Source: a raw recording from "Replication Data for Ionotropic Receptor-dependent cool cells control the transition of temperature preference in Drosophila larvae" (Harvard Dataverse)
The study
The authors examine how Drosophila larvae of different ages choose a temperature, and what the dorsal organ cool cells (DOCCs) contribute. DOCCs are sensory neurons in the head, three per side, each with a cell body and a "dendrite bulb".

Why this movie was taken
It is one of 21 recordings made to follow DOCC calcium during temperature cycles at two ages, 72 and 120 h after egg laying. This live larva is 120 h (late third instar), its head held in PBS between slide and coverslip. Ir21a-Gal4 drives GCaMP6m in DOCCs (grey, brighter when calcium rises); other background is probably cuticle or tissue autofluorescence. Not all DOCCs need be in view. Each frame is a maximum projection of a confocal z-stack, 2.35 s apart, 0 to 201.7 s, 87 frames, 0.298 µm per pixel. Nominal protocol: about 26 °C for 30 s, then cooling towards 14 °C at 30-60, 90-120 and 150-180 s (about frames 14-27, 39-52, 65-78), each followed by 30 s of rewarming. The actual temperature trace is unknown and may be offset by several seconds. Contrast is fixed within this movie only. There is no motion correction, so movement or focus shifts can also change brightness.

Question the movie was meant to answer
Does DOCC fluorescence change with cooling and rewarming at this age, and if so, when and by how much?

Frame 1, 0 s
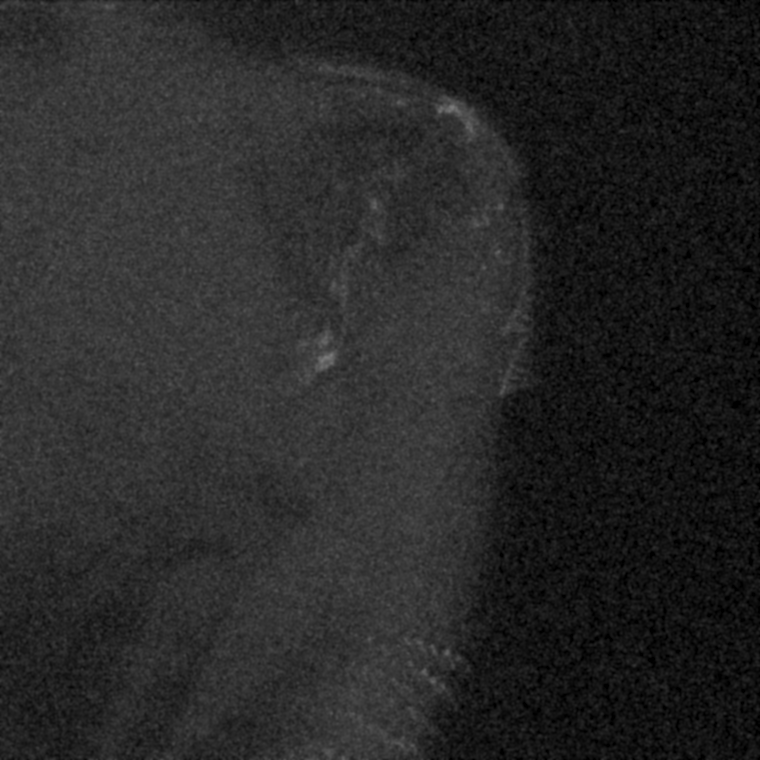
The dorsal organ cool cells are sensory neurons of the larval head. Their cell bodies sit in the dorsal organ ganglion and send dendrites forward to the dorsal organ at the head tip, where each ends in a bulb; their axons carry the signal to the brain. In other work, cooling excites these cells through the ionotropic receptors Ir21a, Ir25a and Ir93a, and warming lowers their calcium (PMC4851551, PMC5052030), so they report the direction of temperature change as well as its value. Two of the three on each side (A-type) usually respond sooner, and usually together; the third (B-type) is the most anterior and slower (PMC11459462). Depolarisation lets calcium in, and GCaMP6m should brighten within a second or so and dim more slowly. The coming cycles ask whether this late third-instar larva's cells still respond in that way, and how strongly.

At nominally 26 °C, before cooling, the neurons appear to be at low resting calcium. Three probable somata form a small, weakly bright cluster inside the head: one brightest, a fainter one just forward of it, and a very faint one beside it. That matches the three cool cells of one side, though the two fainter bodies are close to the tissue background. A faint strand, probably dendrite, runs toward a dim swelling nearer the tip that may be a bulb. Weak reporter expression or depth could also explain the low signal. The signals along the head margin and the rows of denticles are probably cuticular autofluorescence, useful for judging movement.

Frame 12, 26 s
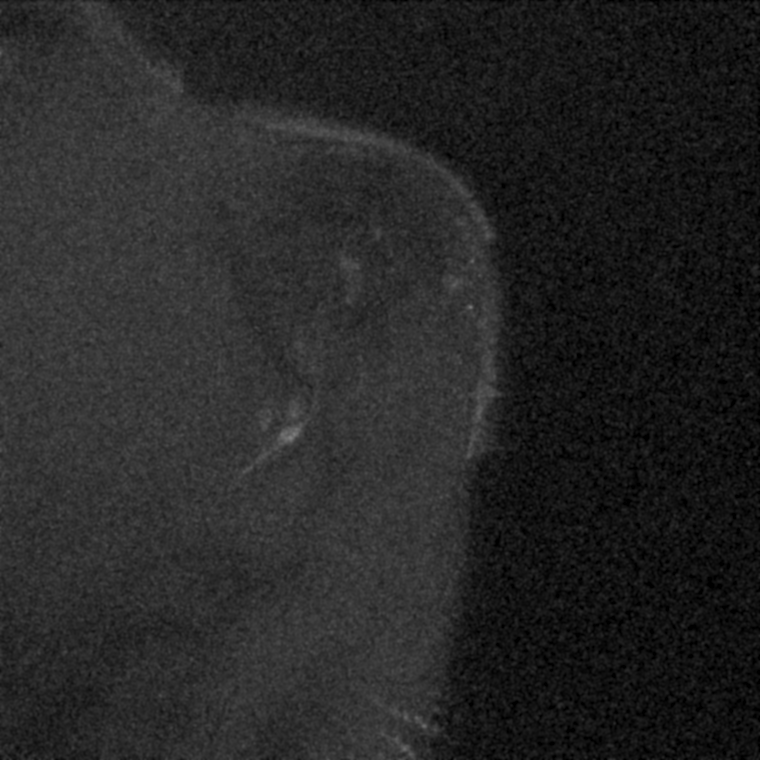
The cool cells stay near their resting calcium level, as expected at a steady nominal 26 °C with cooling not yet due. The brightest soma and its two dimmer neighbours, one just forward of it and one beside it, vary only slightly with no sustained rise, and the dim swelling toward the tip, possibly a bulb, stays weak.

What does change is the larva's posture. The head shifts and changes shape around 14 s, partly returns by 16-21 s, then moves again by 26 s, when the notch between its two lobes becomes sharper. The animal is probably contracting its head and body-wall muscles against the coverslip. Neurons and cuticle move together, and as the head tilts the dendrite strand fades while a thin process trailing rearward from the somata becomes clearer, probably the axon bundle heading for the brain.

The patch at the head tip flares at 14 s and is nearly gone by 21 s, following the movement, so it is more likely cuticle or a surface structure turning through the imaged volume than a calcium response.

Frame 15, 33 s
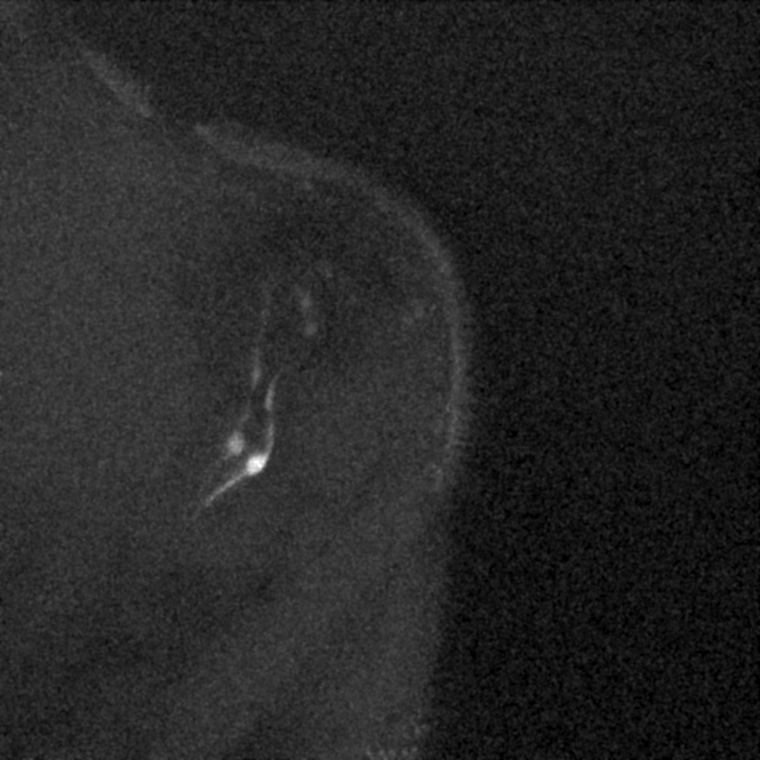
The cool cells have begun to respond, and the timing fits the onset of the first nominal cooling. The brightest cell's soma strengthens slightly at 28 s and about doubles over rest by 30 s. By 33 s it stands about four times as far above the surrounding tissue as it did at rest, the dimmer soma beside it has risen roughly sixfold from a very low start, and two dendrites and the rearward process, probably axons, stand out. Cooling probably opens Ir21a-dependent channels in the dendrites, and the depolarisation then admits calcium through voltage-gated channels across the cell; the order of compartments cannot be resolved here.

The head is still shifting, and better focus may sharpen the neurons. Movement alone is an unlikely cause, because cuticle and surrounding tissue do not brighten with them. The faint body forward of the brightest soma, visible at 28 s, cannot be found at 30-33 s, so it has probably left the imaged depth and its response cannot be judged.

The elongated thickenings along the two dendrites lie only partway to the tip, so they are probably dendritic swellings and not the bulbs. The dim patch nearer the tip barely changes.

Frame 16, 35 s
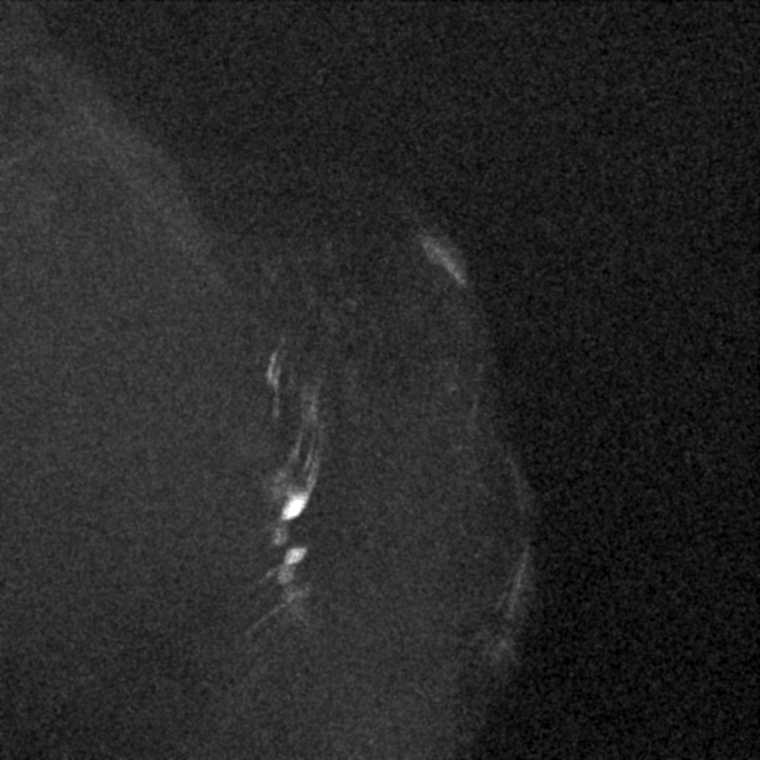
The larva makes a much stronger head movement while its cool cells stay strongly active. The head has changed outline, and the neurons have been carried several soma widths within one frame interval, probably by head and body-wall muscle contraction. Cooling may have provoked this, but the animal was already moving before cooling was due, so the link is only a guess.

The apparent extra somata are probably not newly responding neurons. A bright soma with a dimmer companion recurs along the direction of travel, the dendrites appear as several parallel strands, and part of the cuticle edge is doubled too, as expected if the head moved while the z-stack was being collected. They therefore say nothing about the faint third body seen at rest.

The brightest soma looks at least as bright as at 33 s, perhaps brighter, so calcium probably remains high or is still rising early in nominal cooling. Its weaker copies probably reflect focus rather than falling calcium, so this frame is unreliable for measuring response size.

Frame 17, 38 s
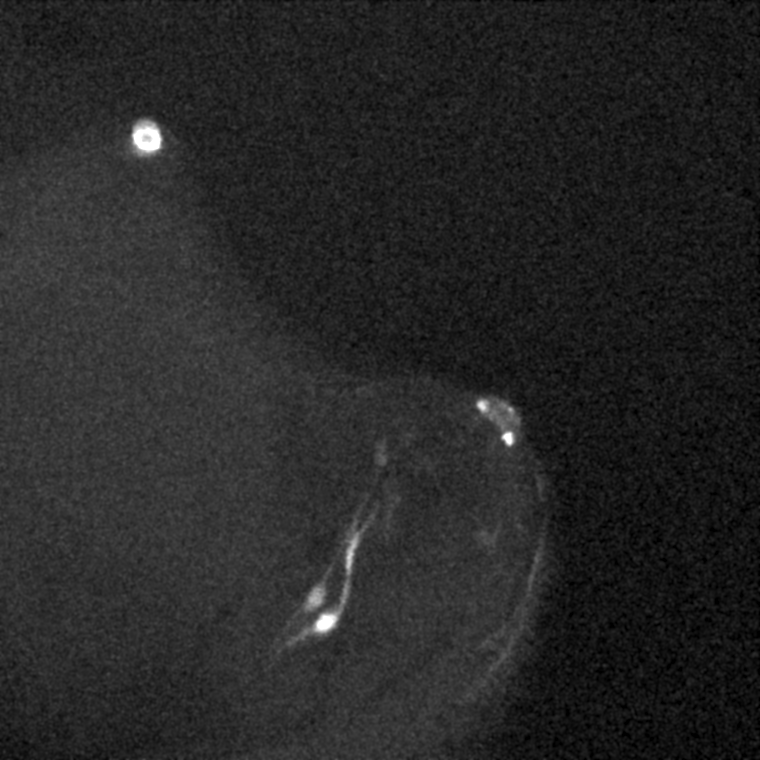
The cool cells are still strongly active about 8 s into nominal cooling, and now that the head has slowed enough to image cleanly they can be counted again. One very bright soma and one dimmer neighbour each send a dendrite forward and appear to join a shared rearward process, probably the axon bundle. The row of somata at 35 s has collapsed to this pair, supporting motion duplication. Calcium in the brighter cell remains well above its pre-cooling level, but its soma is now clipped at display white and focus has changed, so a further rise cannot be judged.

The larva has bent or drawn in its head, deepening the notch between its two lobes and carrying tip and neurons together. Two intense spots now edge the tip patch, and a ring appears on the opposite lobe, across the notch. Both are probably cuticular sensory structures turned into the imaged volume, since the traced dendrites fade well before the tip. The faint swelling forward of the brighter dendrite lies nearer where a bulb should be than the thickening partway along it.

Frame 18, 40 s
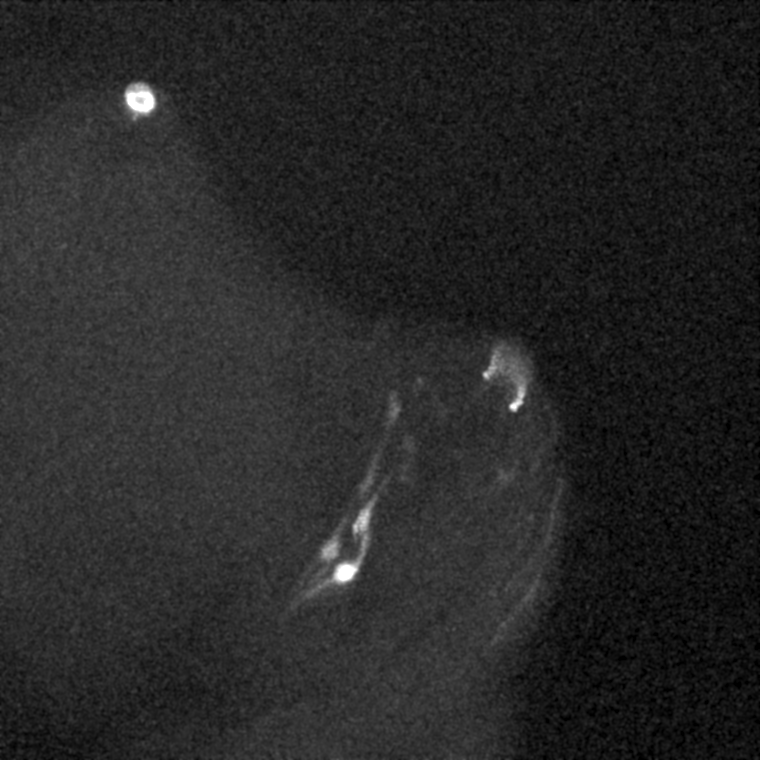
The cool cells remain strongly active about 10 s into the nominal cooling, with no sign of calcium returning to baseline. The brightest soma is still at display white, so a further rise would be hidden. Its dimmer neighbour and both dendrites look stronger, and the dendrites can be followed farther forward, but the head has moved again and better focus could account for this.

The thickening on the brighter dendrite now looks like a compact body with strands around it. It lies about twice as far from the brightest soma as the faint third body did at rest, so it is probably a kink or overlap in the dendrite and not a third soma. The dendrite beside the dimmer soma now leads to the elongated swelling nearer the tip, and a second faint swelling lies beside it; these are now the better bulb candidates.

The neurons travel farther than the tip and the ring, so the larva is probably moving its inner head tissue relative to the cuticle, or tilting its head. The tip patch opens from two spots into an arc, again consistent with a cuticular structure turning.

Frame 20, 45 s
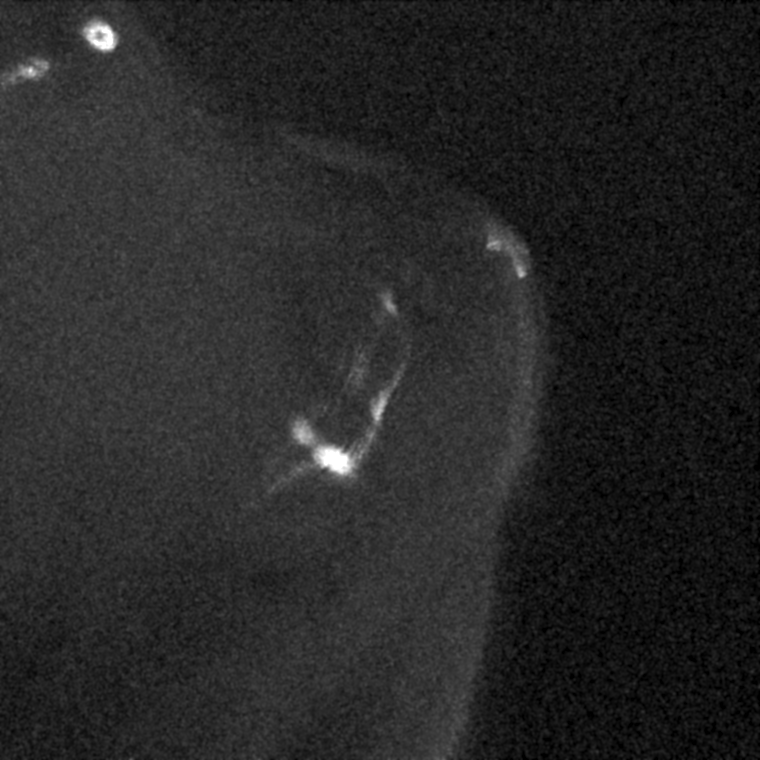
The cool cells stay strongly active about 15 s into the nominal cooling, so the response is sustained rather than a brief transient at its onset. The brightest soma remains at display white; it looks larger and elongated by 45 s, but the fine parallel strands beside it suggest movement during the z-stack, so this is not good evidence for more calcium. The dimmer soma is also brighter at 45 s, though the same movement makes that rise uncertain.

A steadier view at 42 s resolves the compact body on the brighter dendrite into a continuous, kinked process running from soma to a faint forward swelling. A thickening returns at 45 s as the head moves, so overlap or folding of the dendrite is its likely origin. The faint third body seen at rest is not visible here.

The larva is probably relaxing or extending its head, since the notch between the two lobes opens out. The dendrites bow apart, and the dimmer one fades in its middle stretch, more likely from tilt or focus than from falling calcium.

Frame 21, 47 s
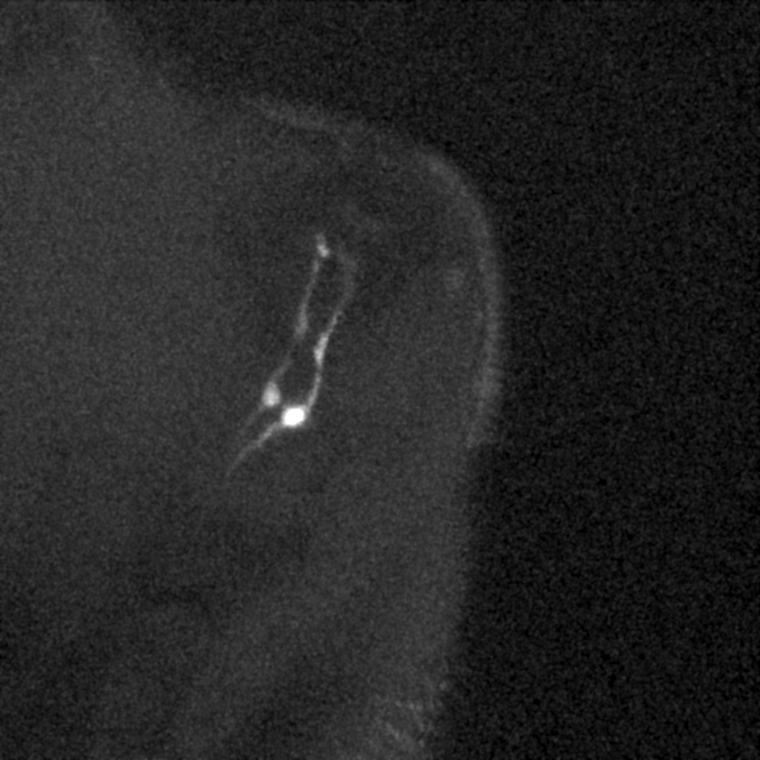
The cool cells remain strongly active about 17 s into the nominal cooling, and a sharper view shows them as two separate neurons. The brighter soma is compact again but still near display white, so its larger, elongated form at 45 s was probably motion rather than extra calcium. The dimmer soma stays raised, with no clear sign of adaptation in either cell.

The dimmer cell's dendrite can now be followed almost continuously to the forward swelling, its probable bulb, so its earlier gap was tilt or focus. Each soma also sends its own process rearward, refining my earlier description of one shared process; these are probably axons that converge farther back. Both dendrites thicken partway along, which makes a local dendritic swelling more likely than a third soma on the brighter one.

The larva has pulled back or rolled its head, carrying the neurons with it. The tip patch and ring vanish while the neurons stay bright, again fitting surface structures turned out of the imaged volume.

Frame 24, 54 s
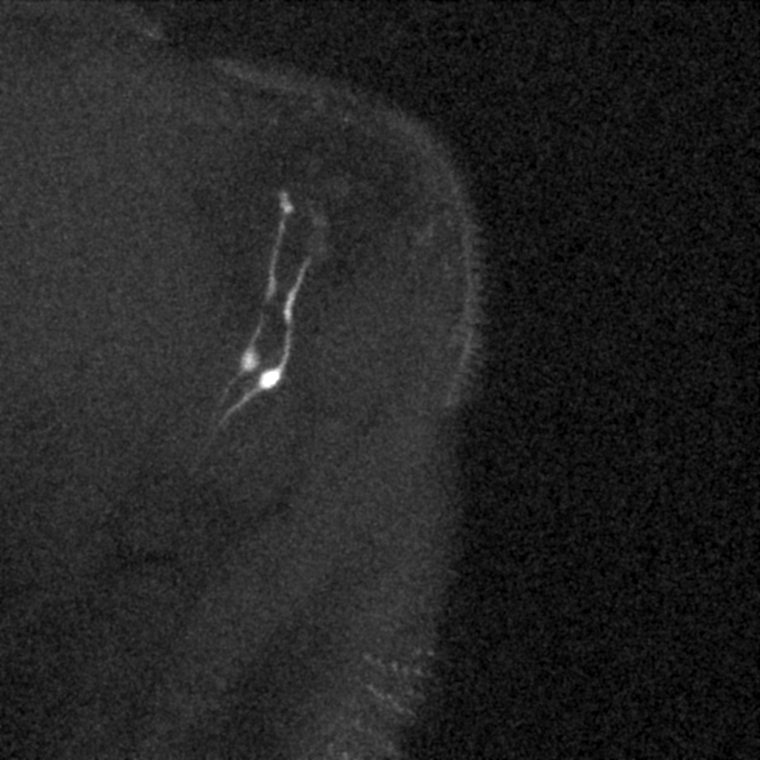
The cool cells hold their calcium high about 24 s into nominal cooling, so the response has lasted nearly the whole ramp with no clear adaptation. That fits cells that report ongoing cooling, with calcium entry continuing to match removal while temperature falls. The dimmer soma, not clipped, stays within about 10% from 47 to 54 s, at roughly ten times its resting height above the tissue, making it the better gauge. The brighter soma looks slightly smaller and less saturated, but sharper focus could do that as easily as a small calcium fall.

The dimmer cell's dendrite now ends in a steady, compact, two-lobed tip, strengthening its case as a bulb; in electron micrographs the bulb is accompanied by a second, bulb-like swelling of the dendrite's inner segment (PMC12169854). The brighter cell's dendrite instead fades abruptly near a broad, faint swelling. That swelling is hardly brighter than before cooling, so it is unlikely to be this active cell's bulb, which probably lies outside the imaged depth. A calcium drop is an unlikely cause of the local fading, because the rest of the dendrite stays bright.

The larva shifts its head more gradually than early in the ramp. Cold may be slowing its muscles, but that is a guess.

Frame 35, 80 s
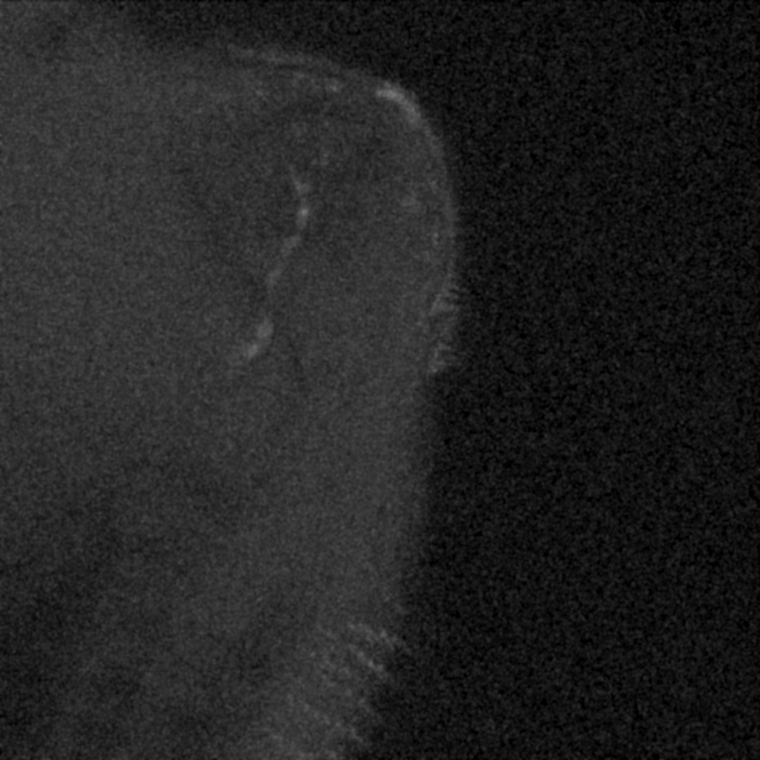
The cool cells are switching off as the nominal rewarming begins. Both stay strongly active to 59 s; the dimmer soma weakens from 61-63 s, halves by about 64 s and is lost by 70 s. The brighter soma holds longer, partly because clipping hides its early fall, then halves by about 70 s. By 80 s it is only about a third of its height before the first cooling, below its starting level. Warming probably closes the cooling-activated channels, including those open at rest, so calcium entry stops and pumps clear it, with indicator decay adding lag. The tip arc also returns, by head tilt or a thermal focus shift, which may exaggerate the dimmer cell's loss; but the brighter cell fades substantially from 70 to 75 s with little movement, favouring a real calcium fall.

The brighter dendrite's compact tip, the probable bulb, comes into view only at 59-63 s, when its soma is about to fall, and then fades a few seconds after the soma. The forward structures are probably moving into focus, so this is weak evidence for slower clearance there. The faint third body also reappears between the somata, in the place it held at rest and about as bright as then, so it is probably the third cool cell.

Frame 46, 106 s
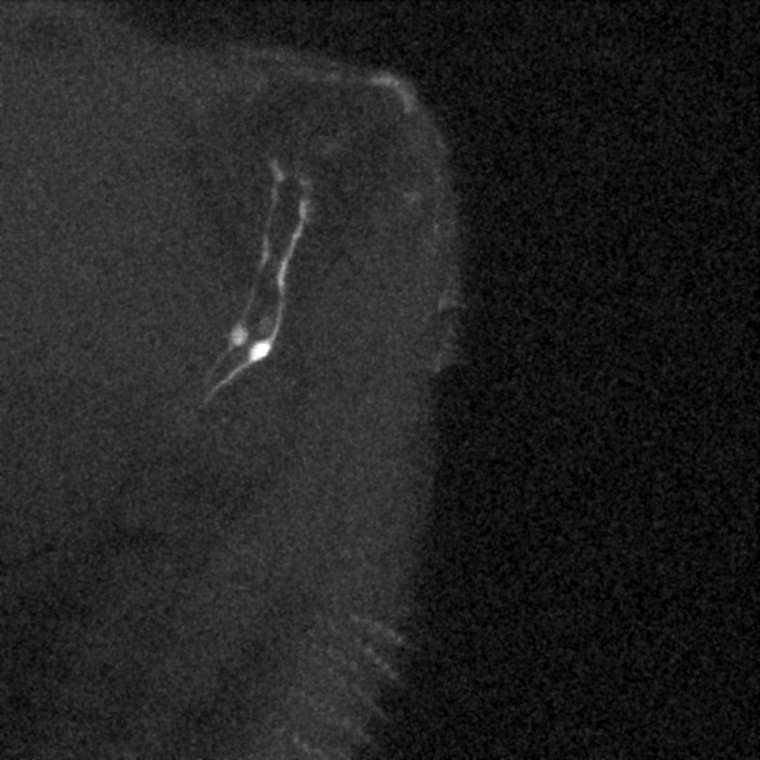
The cool cells finish switching off and then fire again on the second nominal cooling, so the response is repeatable. Both are at their weakest from 80 to 91 s, well below their level before the first cooling, as expected if warming suppresses resting calcium entry. A rearward process, probably an axon, strengthens by 94 s; the brighter soma rises clearly by 96 s, about 6 s after nominal onset, and both somata and dendrites are strong by 101 s. The axon's early lead could reflect spike-driven calcium entry, but tilt or focus could also reveal it first, and the bulbs become clear only at 103-106 s. The brighter soma is again clipped from about 101-103 s. The tip patch returns only at 106 s, after most of this rise, so movement does not readily explain it.

Both dendrites now end in compact forward tips, supporting bulbs there.

The faint body between the somata stays at its resting brightness while its neighbours brighten. It is the most anterior soma of the three, which is where the slower B-type cool cell sits in other work (PMC11459462), so it is probably that cell, responding little or lying out of focus. It supplies most of the soma signal left at 80-91 s.

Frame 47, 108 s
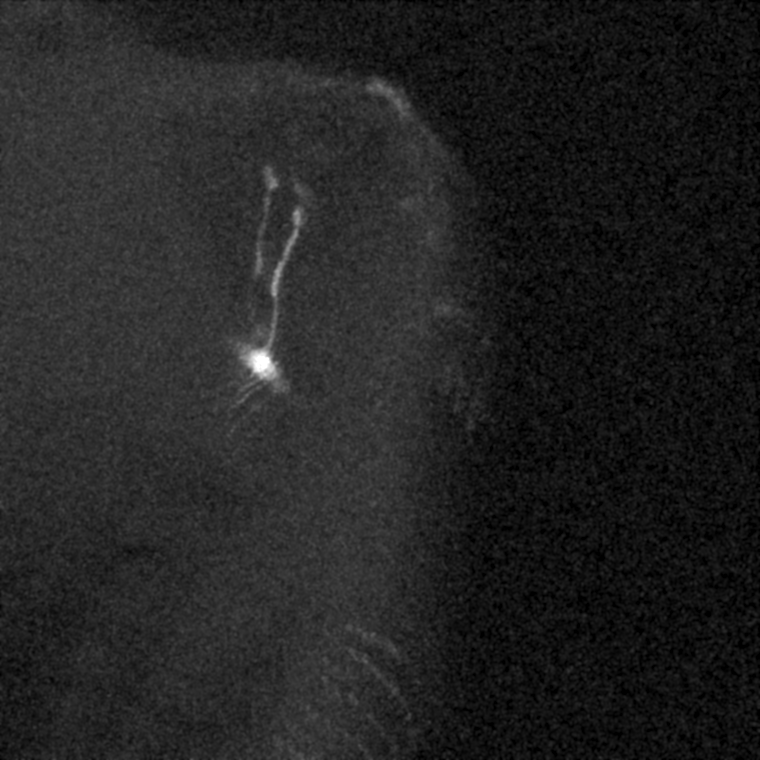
The cool cells remain strongly active about 18 s into the second nominal cooling, but a head movement makes their somata unreliable for measuring it. The brighter soma stays near display white and gains a ragged halo, the dimmer soma can no longer be separated from it, and the rearward process splits into parallel strands. This is the motion duplication seen at 35 s, not a calcium surge, the loss of a cell or new axons.

Both forward dendrites and their compact tips stay fairly sharp and similarly bright, so they are the better gauge here and argue against any large calcium fall. They may lie in slices collected at a calmer moment than the somata. The gap in the dimmer cell's proximal dendrite is therefore probably displacement or focus.

The larva is probably contracting or rolling its head, since the flank bulges outward and the denticle rows shift. The probable third soma cannot be judged in this blur.

